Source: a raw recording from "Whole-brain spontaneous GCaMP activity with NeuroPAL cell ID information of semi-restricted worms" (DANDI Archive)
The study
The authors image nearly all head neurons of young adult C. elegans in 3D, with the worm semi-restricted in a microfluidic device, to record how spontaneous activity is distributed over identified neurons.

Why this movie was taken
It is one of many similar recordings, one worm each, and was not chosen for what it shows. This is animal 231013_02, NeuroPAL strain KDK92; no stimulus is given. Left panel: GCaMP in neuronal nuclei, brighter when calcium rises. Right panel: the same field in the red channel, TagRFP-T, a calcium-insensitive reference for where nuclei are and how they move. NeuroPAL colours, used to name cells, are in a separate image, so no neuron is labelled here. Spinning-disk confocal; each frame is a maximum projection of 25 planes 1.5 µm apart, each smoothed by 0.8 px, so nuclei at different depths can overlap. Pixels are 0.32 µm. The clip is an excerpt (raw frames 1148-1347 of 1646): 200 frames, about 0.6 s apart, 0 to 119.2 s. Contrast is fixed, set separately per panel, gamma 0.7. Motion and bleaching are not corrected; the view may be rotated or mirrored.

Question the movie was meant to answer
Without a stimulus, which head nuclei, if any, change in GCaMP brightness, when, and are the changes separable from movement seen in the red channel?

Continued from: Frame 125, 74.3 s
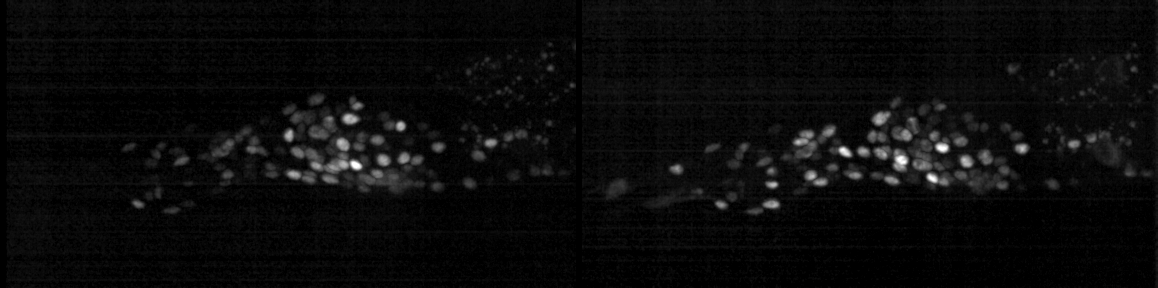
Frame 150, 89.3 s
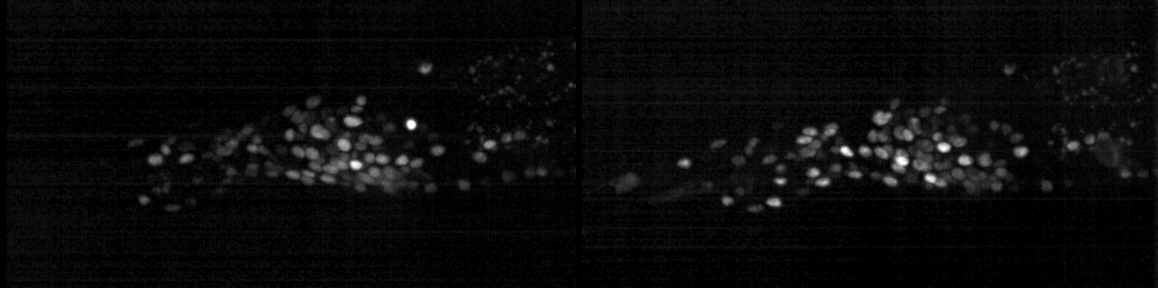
A new set of neurons switches on during and after a third shortening of the head. Between 77.9 and 83.9 s the most anterior nuclei pull nearly 4 µm tailward and swing 1.5 to 2.5 µm sideways, while the ganglia move about 1.8 µm and the trailing nuclei about 1 µm. Head muscle is therefore probably contracting more than the body behind, with a bend of the nose.

An isolated neuron between the ganglia and gut, undetectable in GCaMP at 81.5 s, starts up at about 82 s and reaches roughly seven times its resting level by 89.3 s; its TagRFP-T is visible throughout, so this is a convincing calcium rise. Two nose neurons follow from about 85 s, one peaking by 88 s and the other still climbing, and a third anterior neuron brightens more slowly. A neuron at the rear lateral edge of the ganglia jumps between 86.9 and 88.7 s to become the brightest GCaMP nucleus. Meanwhile the anterior-edge neuron falls by nearly half, and the persistent cell dips slightly.

The rear lateral nucleus also slides about 3 µm past its neighbours, perhaps by tissue shear, but its jump comes seconds after most of that slide. Head shortening followed by staggered recruitment could mark a switch in motor state, such as a turn, but that is a guess.

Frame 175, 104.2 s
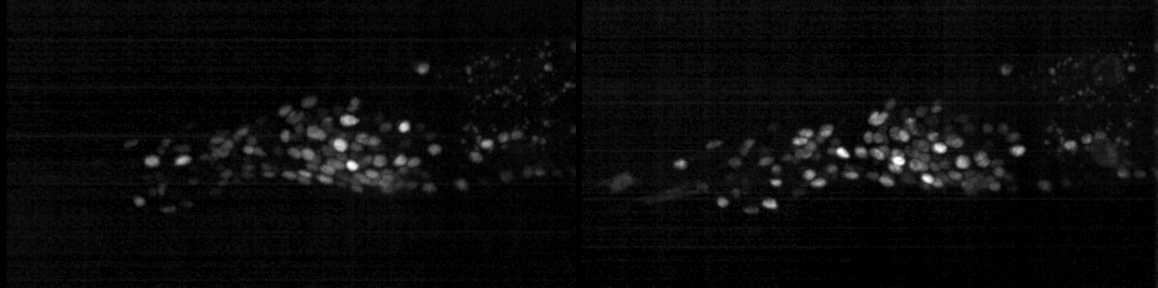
The newly recruited neurons part ways: some reach a peak and decay while others keep building. The neuron at the rear lateral edge stays at the display ceiling in GCaMP to about 95 s, then fades steadily to 104.2 s, though it is still bright. This fast rise and slow fall fits brief strong drive followed by calcium clearance, but its TagRFP-T is too faint to be a firm control. The isolated neuron near the gut peaks at about 92 to 97 s and then loses nearly a third. Near the nose, the brief neuron is back near rest by about 97 s, a second climbs to almost twice its 89.3 s level near 96 s before falling, and a third rises throughout, by about 65%, with TagRFP-T nearly flat. A neuron in the middle of the ganglia also brightens, most clearly from 97 s, without a TagRFP-T gain. The persistent neuron in the dense ganglia holds its level.

The worm creeps only about 1 µm noseward, while the rear lateral nucleus moves nearly 2 µm, mostly before 94 s. Its decay comes largely after this shear, so the activity changes do not track movement. A gradual handover between motor-related or sensory circuits is possible, but a guess.

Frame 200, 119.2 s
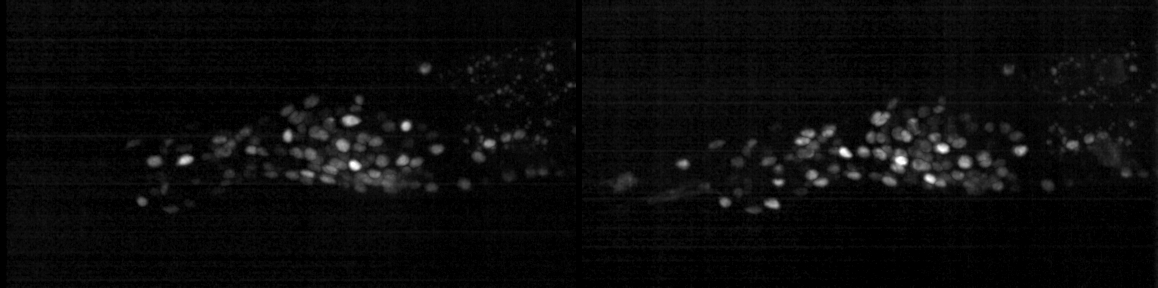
A neuron whose calcium was clearing is driven again, while the cell that had been building up declines. The rear lateral neuron brightens sharply in GCaMP between 104.2 and 106.6 s, stays near its peak to about 109 s, then fades slowly to 119.2 s. The mid-ganglia neuron peaks near 106 s and dims by about a quarter to a third with no clear TagRFP-T loss, so the gradual handover suggested earlier looks unlikely. The neuron at the anterior edge of the ganglia, the one that switched on with the second retraction, rises again from about 104 s, doubles by 111 s and stays bright. Its rise and the mid-ganglia fall could be reciprocal drive, but one exchange cannot show it. One anterior neuron, which dimmed early in the recording, goes on brightening and ends above its starting level.

All nuclei shift together by just under 1 µm tailward, mostly in one step at about 113 s in both channels, after these changes began, so movement did not produce them, and the step itself evokes no new rise. The persistent neuron in the ganglia holds its level. Without a stimulus, then, a limited set of neurons switches at separate times while most change little, and not every transient accompanies a visible retraction.

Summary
Head ganglia around the pharynx use largely graded signals to set motor state, and nuclear GCaMP reports their calcium over seconds. For the first 21 s the head crept noseward and lengthened while two ganglion-edge neurons slowly brightened. An abrupt 3.6 µm retraction at 21.6 s was followed, from about 22.8 s, by a calcium rise in one ganglion neuron, while several bright neurons dimmed; these changes largely reversed over the next ten seconds or so. A larger retraction (42.5-46 s) came with a wider switch. That neuron, an anterior-edge, a lateral and a mid-ganglia neuron began rising with the movement, and the formerly brightest neuron and several of its neighbours then began a long decline. The first neuron stayed high to the end, the lateral one was back near baseline by 80 s, and the anterior-edge one faded slowly until about 100 s. A third, nose-weighted shortening (78-84 s) accompanied recruitment of an isolated neuron near the gut (82 s), nose neurons (85 s) and a rear lateral neuron (87-89 s, again at 105-107 s). The anterior-edge neuron rose again from 104 s. Most nuclei changed little.

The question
Yes for the large changes. Several nuclei change in GCaMP without a matching TagRFP-T change: the persistent neuron (22.8-40 s, then from 43 s), the anterior-edge (43-100 s, then from 104 s), lateral (44-80 s) and mid-ganglia neurons, the isolated neuron (from 82 s) and nose neurons (from 85 s). The declining group also loses GCaMP well beyond TagRFP-T. The rear lateral neuron's jumps are very probably calcium, but its reference is faint. Signals are separable from displacement, though not from behaviour, since three episodes began with or soon after head shortening. Small backward slips (32-35 and 113 s) evoked no comparable rise. The brightest cells reach the display ceiling, so their plateaus are lower limits, and overlapping nuclei and missing identities leave small changes and cell names unresolved.

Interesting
Opposed groups: as one neuron rose after the first retraction, others dipped and then recovered; at the second retraction the opposition was broader and lasted. Opposed AVA and RME activity is known in restrained worms [PMC13661047], so backward- and forward-related circuits are plausible. Confidence is good in the opposition, low in the identities. NeuroPAL identification and silencing one group would test it.

The same neuron rose with two retractions, first for about ten seconds, then with a plateau of over a minute that outlasted movement. It may encode a reversal-related state or feedback from movement. Two events cannot show cause, and it was already near the ceiling at the third. More retractions per worm, and imposed movement, would test it.

The initially brightest neuron fell to about a quarter of its former level or less, while its TagRFP-T lost only about 15% and most nuclei kept their GCaMP. Bleaching is therefore an unlikely main cause; a tonic state probably ended at the second retraction. Whether it returns in the rest of the recording would test this.

